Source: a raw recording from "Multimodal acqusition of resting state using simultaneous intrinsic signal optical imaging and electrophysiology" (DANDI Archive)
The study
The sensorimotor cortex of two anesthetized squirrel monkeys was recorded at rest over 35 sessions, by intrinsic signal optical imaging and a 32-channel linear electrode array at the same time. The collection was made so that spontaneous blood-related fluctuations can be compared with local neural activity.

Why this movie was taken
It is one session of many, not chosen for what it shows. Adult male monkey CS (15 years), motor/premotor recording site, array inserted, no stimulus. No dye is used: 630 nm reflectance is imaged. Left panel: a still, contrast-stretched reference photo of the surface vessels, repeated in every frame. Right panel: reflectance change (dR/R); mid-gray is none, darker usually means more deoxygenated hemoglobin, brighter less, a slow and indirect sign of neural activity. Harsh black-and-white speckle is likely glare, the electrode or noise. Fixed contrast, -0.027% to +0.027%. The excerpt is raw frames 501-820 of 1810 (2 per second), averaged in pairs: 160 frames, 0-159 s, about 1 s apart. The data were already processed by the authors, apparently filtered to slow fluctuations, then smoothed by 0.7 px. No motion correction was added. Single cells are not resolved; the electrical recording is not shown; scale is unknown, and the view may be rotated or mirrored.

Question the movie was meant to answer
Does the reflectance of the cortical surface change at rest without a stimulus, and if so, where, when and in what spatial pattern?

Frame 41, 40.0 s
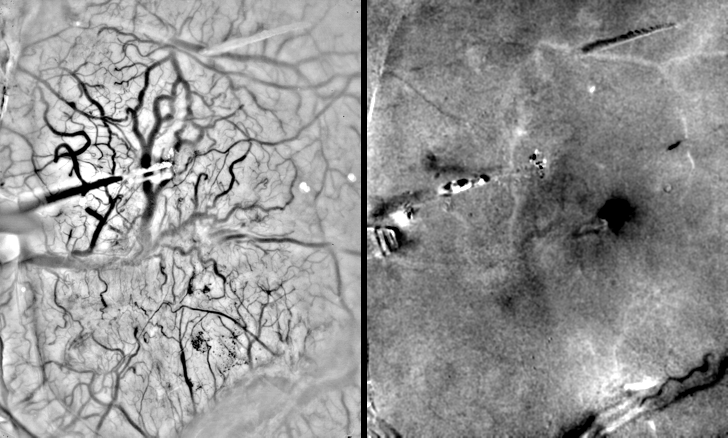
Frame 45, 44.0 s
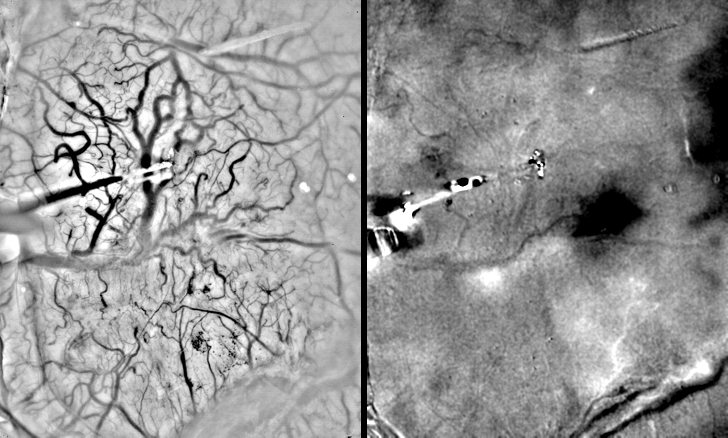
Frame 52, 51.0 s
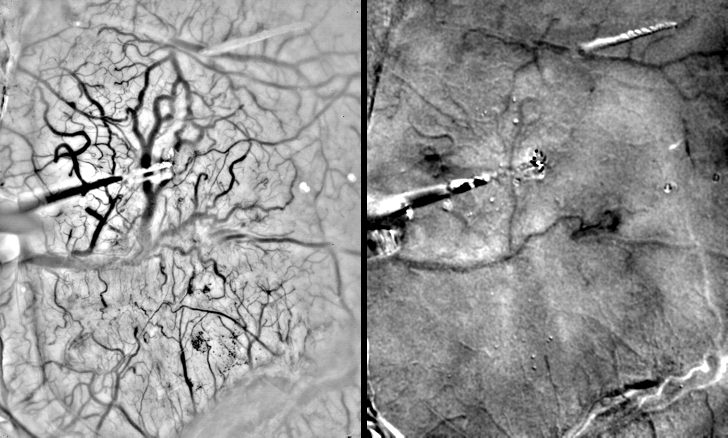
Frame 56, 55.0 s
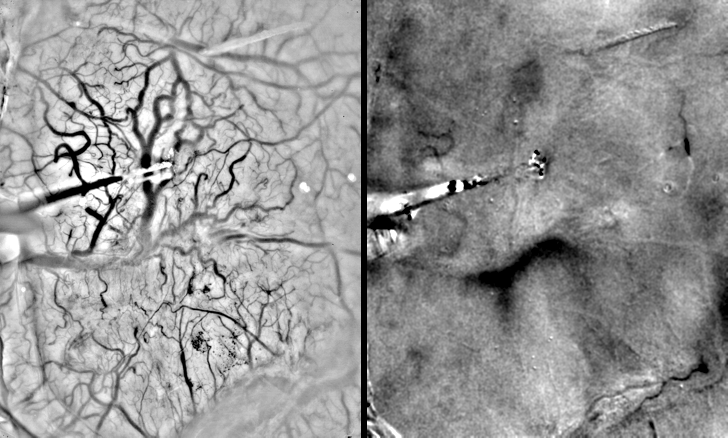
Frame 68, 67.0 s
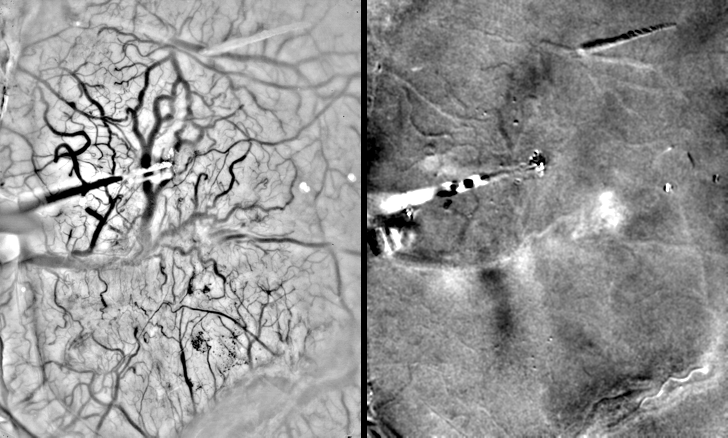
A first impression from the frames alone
Dark and bright episodes about 70 s apart fill nearly the same angular patch and the same outflow vessel. Seen: at 44-45 s the tip site is an angular dark patch with a straight side toward the transverse vessel and a vessel leaving its corner. At 113-114 s it is bright with nearly the same outline, straight side, corner and vessel, like a sign-inverted copy. Established: at 630 nm, less deoxygenated hemoglobin brightens tissue. Inference: one anatomically fixed supply-and-drainage unit may be driven both ways. A fixed fluid pocket could also show both signs. The second dark focus (94-100 s) is rounder and lies off this outline, so the unit may have more than one mode. Saturated display can make outlines look more alike than they are.

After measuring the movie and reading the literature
Same brain patch swings dark and bright
In one resting recording from one monkey, a small patch of cortex darkens and later brightens with nearly the same outline, as part of an irregular slow alternation in which other dark episodes have different shapes; the patch overlaps a place where an electrode array sat in another session of the same animal.

The tests that would decide this cannot be run here: the unfiltered 1810 frames, session dates, a second wavelength or flow signal, and the electrical recording are missing. What follows is one clip from one animal.

The cortex beyond the array tip holds a territory whose red-light reflectance swings strongly both ways. Contours below the display clip show that the dark patch at 44 s and the bright one at 113 s share most of their ground: overlap 0.68-0.72 at three thresholds, 0.81 with matched area, with a corner and adjoining vessel in both. That part of the reading stands.

It must be narrowed. Only 1 of 3 strong dark episodes has this outline; those at 94-99 and 127 s overlap the 113 s patch by 0.37-0.48. The two named episodes are a picked pair from an irregular alternation with ten zero crossings. An ellipse fitted to the 113 s patch overlaps the 44 s patch by 0.78, so shared place, size and elongation explain nearly all of the match. The vessel follows along its whole length in 2 of 4 windows, partly in one and not in the 80-105 s one, and no outward delay is resolved. An outflow vessel, or a supply-and-drainage unit, is therefore not shown.

Processing could have produced part of it. The data are limited to about 0.01-0.1 Hz with the frame median near zero, so a single transient would gain opposite-sign lobes with its own outline. This does not choose the place, and the 113 s episode is late and strong, but the point cannot be tested without raw data. The excerpt is 320 of 1810 frames, averaged in pairs.

Why this place? Session rec_16217855 of the same monkey registers onto this field by translation. Its array enters at about (235,232), 20 px from the variability peak here; about 3% of the window I chose lies so near, a post hoc figure for one site. The patch contains that point in 5 of 7 frames tested, not at 71 and 97 s. This movie's photo shows a mottled spot and hazy vessels there, while its own entry site looks unmarked in 855, hinting that 855 came first. In 855 the surround is quiet, but fluid covers the site.

I favour real local blood-related swings (about 70%), at a penetration-altered site or an intact territory with equal odds. Leftover fluid, processing and motion share the rest. No other movie of 5 matched the best overlap (0.83 against at most 0.77). Nearest opened paper is PMC6099526: focal slow haemoglobin oscillations with participating vessels on human cortex. New here is only the outline comparison and the overlap with another array's entry.

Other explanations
1. Intact territory with spontaneous vasomotion or local neural drive, overlap with the other array coincidental (35%). For: local slow oscillations are known; two frames of seven exclude the entry point. Against: overlap has about 3% chance, post hoc; site not a focus in 855, though covered by fluid there.
2. Residual fluid or film at the entry site changing glare or path length (15%). For: 855 shows a droplet outline there; IoU with it is 0.62 at 127 s, 0.38-0.40 at 44, 47, 113, 117 s; vessels look hazy in this movie's photo. Against: IoU 0.22 at 71 s and 0.05 at 97 s; no rim seen here; a vessel 85 px long takes the same sign.
3. Filtering, frame-mean removal or 2 Hz aliasing of pulse or ventilation as the main source of the matched opposite signs (10%; contribution likely). A band-passed single transient leaves opposite lobes with its own outline, which could explain bright 26 and 60 s around dark 45 s. Against: 113 s is 68 s later with another dark episode between, and is fully clipped, so not a weak ring; source place is focal. Not testable without raw data.
4. Motion or focus (5%). For: r 0.53 with one motion axis. Against: 0.5-3% of fine structure at the key frames; vessel profile at 44 and 113 s is a single narrow dip or peak, though it is edge-like at 103 s.
Display clipping as the cause of matched outlines: rejected, overlap holds at 0.010-0.020%.

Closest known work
Nearest, opened: PMC6099526. Human cortex during surgery: slow oxy/deoxyhaemoglobin oscillations in focal regions, e.g. 22-23 s periods, some near motor and somatosensory cortex, with small vessels taking part in a single region. Same: a local region and its vessels swing both ways. Differs: human, periodic, both haemoglobins resolved, no dark-versus-bright outline comparison, no electrode site. Left as new: only the outline comparison in one clip and the overlap with another session's array.
PMC12221400 (opened, passages): review of hypoxic pockets in mouse cortex, nearer venules; focal and transient like the dark phase, but mouse, oxygen sensor, one sign.
PMC10518810 (opened, keywords only): squirrel monkey resting fMRI networks; no match at this scale.
Not opened: PMC12340613 (capillary stalls cause local hypoxia), PMC3235153 (vasomotion in cat thalamus), PMC12285523 (low-frequency artery oscillations in mice).
Haemodynamic change around electrode penetrations was not searched: quota used up.

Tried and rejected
Clipping as cause of the matching outline (rejected). Boundary on visible vessels (not consistent). Outflow direction (not resolved; far leads near by 0.4 s). Motion as main cause. Registering rec_16217854, rec_16217853 and, as a negative control from the other monkey, rec_16217860 gave NCC <=0.25, while 855 gave 0.56 by the same measure; rec_16217873 was not tried. First registration script failed for lack of SIFT. Search on electrode damage refused, no quota. Not measured: whether this movie's own entry site is a focus in 855.

